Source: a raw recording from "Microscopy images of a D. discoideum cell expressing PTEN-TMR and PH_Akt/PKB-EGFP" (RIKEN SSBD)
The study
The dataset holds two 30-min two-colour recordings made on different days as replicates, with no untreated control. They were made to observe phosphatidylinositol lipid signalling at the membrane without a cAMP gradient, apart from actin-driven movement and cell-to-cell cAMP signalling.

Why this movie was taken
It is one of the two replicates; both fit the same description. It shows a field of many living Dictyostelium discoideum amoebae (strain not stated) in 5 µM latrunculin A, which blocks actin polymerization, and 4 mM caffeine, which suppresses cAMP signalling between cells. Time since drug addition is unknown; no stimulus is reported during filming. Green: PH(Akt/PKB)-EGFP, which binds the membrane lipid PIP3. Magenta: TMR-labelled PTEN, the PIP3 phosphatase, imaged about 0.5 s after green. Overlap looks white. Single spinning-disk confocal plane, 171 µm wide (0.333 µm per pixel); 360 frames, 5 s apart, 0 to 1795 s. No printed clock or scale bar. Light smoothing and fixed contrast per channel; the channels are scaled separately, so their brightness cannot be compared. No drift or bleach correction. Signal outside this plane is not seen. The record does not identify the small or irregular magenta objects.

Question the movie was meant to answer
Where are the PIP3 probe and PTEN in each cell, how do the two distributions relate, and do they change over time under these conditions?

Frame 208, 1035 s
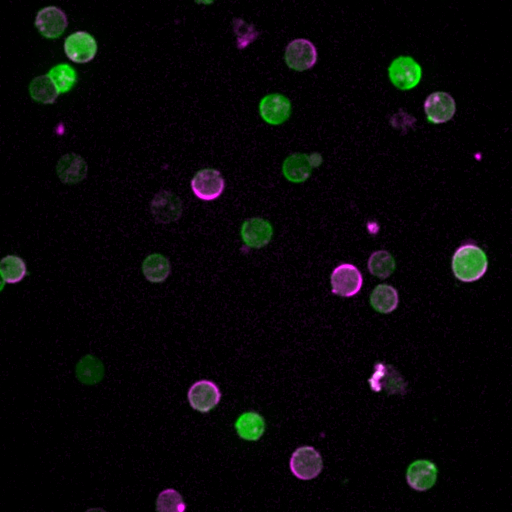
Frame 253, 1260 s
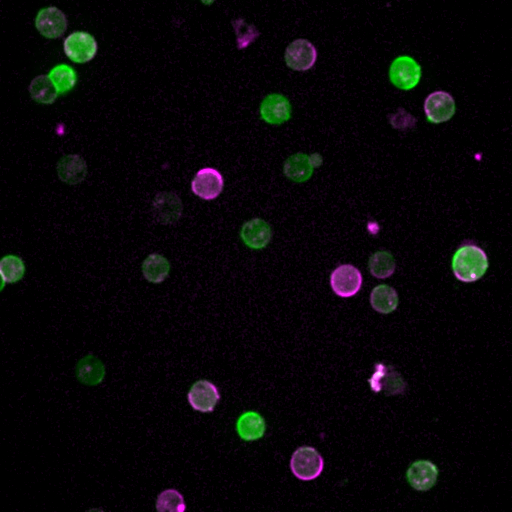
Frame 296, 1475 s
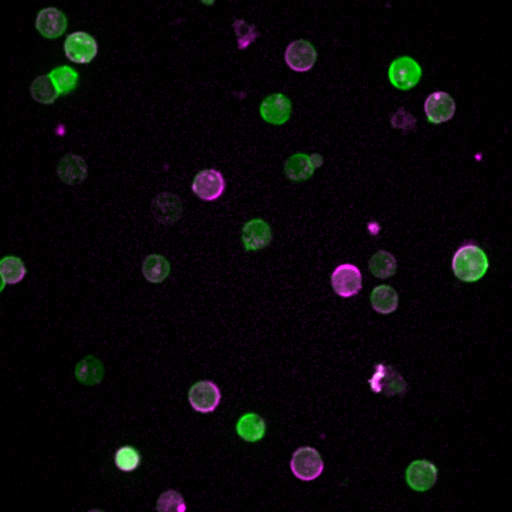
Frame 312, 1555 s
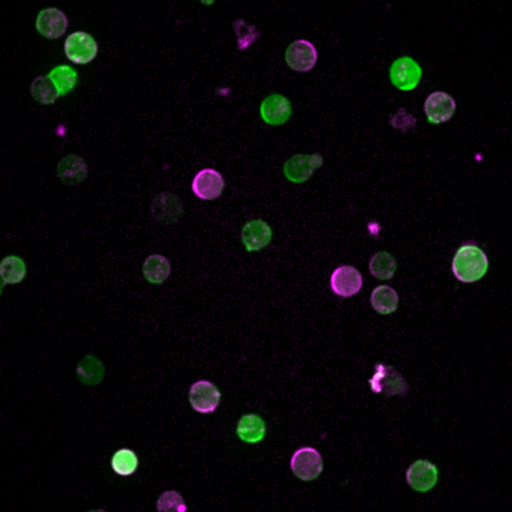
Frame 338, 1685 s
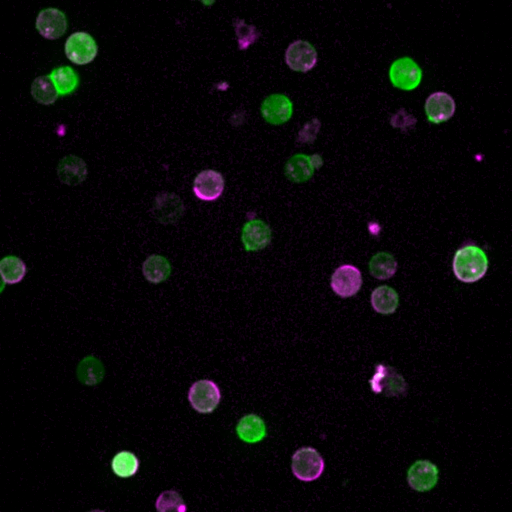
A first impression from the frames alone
Reversals, side-to-side exchange and vanishing crescents could be one tilting wave axis, not different modes. Seen: one cell splits PTEN onto two sides and then runs the other way, while another spreads PTEN around most of its rim before it remains on the opposite side, although it made compact half laps earlier. Established geometry: one plane through a domain circling on a sphere shows rotation when the rotation axis is upright, but side-to-side flips or fading when the axis is tilted, and the apparent sense inverts if the axis turns past the plane. Inference: slow wandering of the axis could produce all three behaviours without any change in the circuit. The notes use out-of-plane motion for fading but do not apply it to reversal.

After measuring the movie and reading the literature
Wave reversals do not fit one tilting patch
In drug-rounded amoebae the PTEN zone circling the cell edge often breaks into a two-sided pattern and restarts the other way, which a single round patch on a slowly tilting axis does not reproduce; whether the pattern slips over the unseen top or bottom of the cell, as published three-dimensional imaging of PIP3 shows, cannot be tested in one plane.

The test that would settle this, following the whole membrane in three dimensions, cannot be run on one confocal plane. The one indirect test of out-of-plane motion available here gave no general support: when rim PTEN dims, the interior is up in 46 of 91 dips and down in 45. In the central cell it was never up (0 of 6), but 7 of 13 cells show the opposite tendency. Release into the cytosol and haze from a domain at the pole would both do that.

What is seen: PTEN and PIP3 zones circle the rim of rounded amoebae. The central cell reverses. PTEN runs one way until about 1075 s and the other from about 1130 s, and at 1145 s two PTEN arcs (167 and 138) are separated by gaps of 7 and 31, noise 14. The weaker left spot before 1135 s is partly a fixed landmark. The second example is not a side exchange: its crescent passes the intermediate angles from 255 to 91 degrees between 1475 and 1595 s.

In 13 selected cells of two movies there are 63 reversals, 30 of them in the replicate. One-lobed polarity falls below half at 54 of 63, against 37.7 expected from other windows. Nine keep their polarity, so some crescents may simply stop and turn.

The proposed model, one compact patch on a slowly tilting axis, fails in its circular form. At 31 of 33 low-polarity reversals the two-lobed component exceeds 0.15, against at most 0.11 in cap simulations. Requiring steady speed and slow turning costs 0.12-0.31 of R2 in 13 of 13 cells, against 0.01 in a simulated tilting cap. That tracking test is one-sided, because the model also fits a ring control. Irregular or near-hemispheric domains with a wandering centre remain possible, as do extinction and new nucleation.

Could the data handling produce this? A single plane can turn smooth three-dimensional motion into apparent reversals, fading and jumps; that is the open question. Rim averaging, smoothing and clipping did not create the split, which is visible in the frames. Interior values include haze from other planes.

The source paper could not be read. The idea is in print: PMC8479871 reports horizontal, vertical and transient PIP3 waves and a clockwise/anticlockwise change around a phase singularity; PMC11079865 simulates vertical fronts in equatorial kymographs. What is left is the PTEN partner and the counts, in these 13 cells only.

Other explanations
1. First reader's compact patch on a slowly tilting axis (about 5% in its circular, steady form). For: tilting-cap simulations also lose polarity at reversals. Against: 31 of 33 and 13 of 13 above. A non-circular domain on a wandering axis survives and is part of the preferred explanation.
2. Local extinction and new nucleation, or splitting and annihilation, within the membrane (about 35%). For: two arcs, chevrons, and rim-interior anticorrelation in 7 of 13 cells. Against: none decisive; the central cell's interior did not rise at any of 6 dips. Not excluded.
3. In-plane stop and reverse: 9 of 63 reversals keep |Z1| at half or more (counted), and the central cell turns at 400-500 s with a full crescent. A minority mode, so one cause need not serve all.
4. Cell rotation, focus drift, repeated frames: disfavoured by static landmarks, constant radius in the central cell and no duplicate frames.

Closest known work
Nearest: PMC8479871 (opened), 3D PIP3 imaging of actin-inhibited Dictyostelium. Same: horizontal waves, vertical waves and transient spots, with peripheral kymographs; 'irregular complex shaped domains'; text and the Fig. 5D caption describe a clockwise/anticlockwise change by rotation around a phase singularity. Differs: PH only, no PTEN, no count of reversals in the passages read. Left as new: the paired PTEN pattern at reversals and its counts, not a mechanism.
PMC11079865 (opened): simulations; vertically travelling fronts give vertical lines in an equatorial kymograph. Differs: model only.
PMC6203803 (opened): PTEN/PH waves in latrunculin and caffeine, period 95 s; the passages read do not mention reversals.
PMC6432713 and PMC10933043, both opened: peripheral travelling waves; reversal not treated in the passages read.
Hörning and Shibata 2019: cited there; a PMC id tried from memory was not available. PMC3199247, PMC2851664: abstracts only, not opened.

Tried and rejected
Interior-PTEN test: supported out-of-plane motion in the central cell but not in general (46 of 91 dips up; significant negative correlation in main 9, 12, 15, 17 and other 0, 11, 13; positive in main 1, 6, 19 and other 2, 10), so dropped as evidence. Low |Z1| at reversals: base rate in other windows is already 29-89% per cell, so only a moderate excess. Rotary trade-off (a+b constant): ring stop-and-go simulations pass it too. Local PH intervals: simulated tilt and stop-reverse barely differ. Cap tracking: also fits a ring negative control (0.91), so only its failure is informative; the coarse grid, fixed speed with 25% tolerance and three trial periods may inflate the loss, and even the free cap reaches only 0.32-0.83. Arc counts in dim cells are noise-dominated. First crop missed the cell.

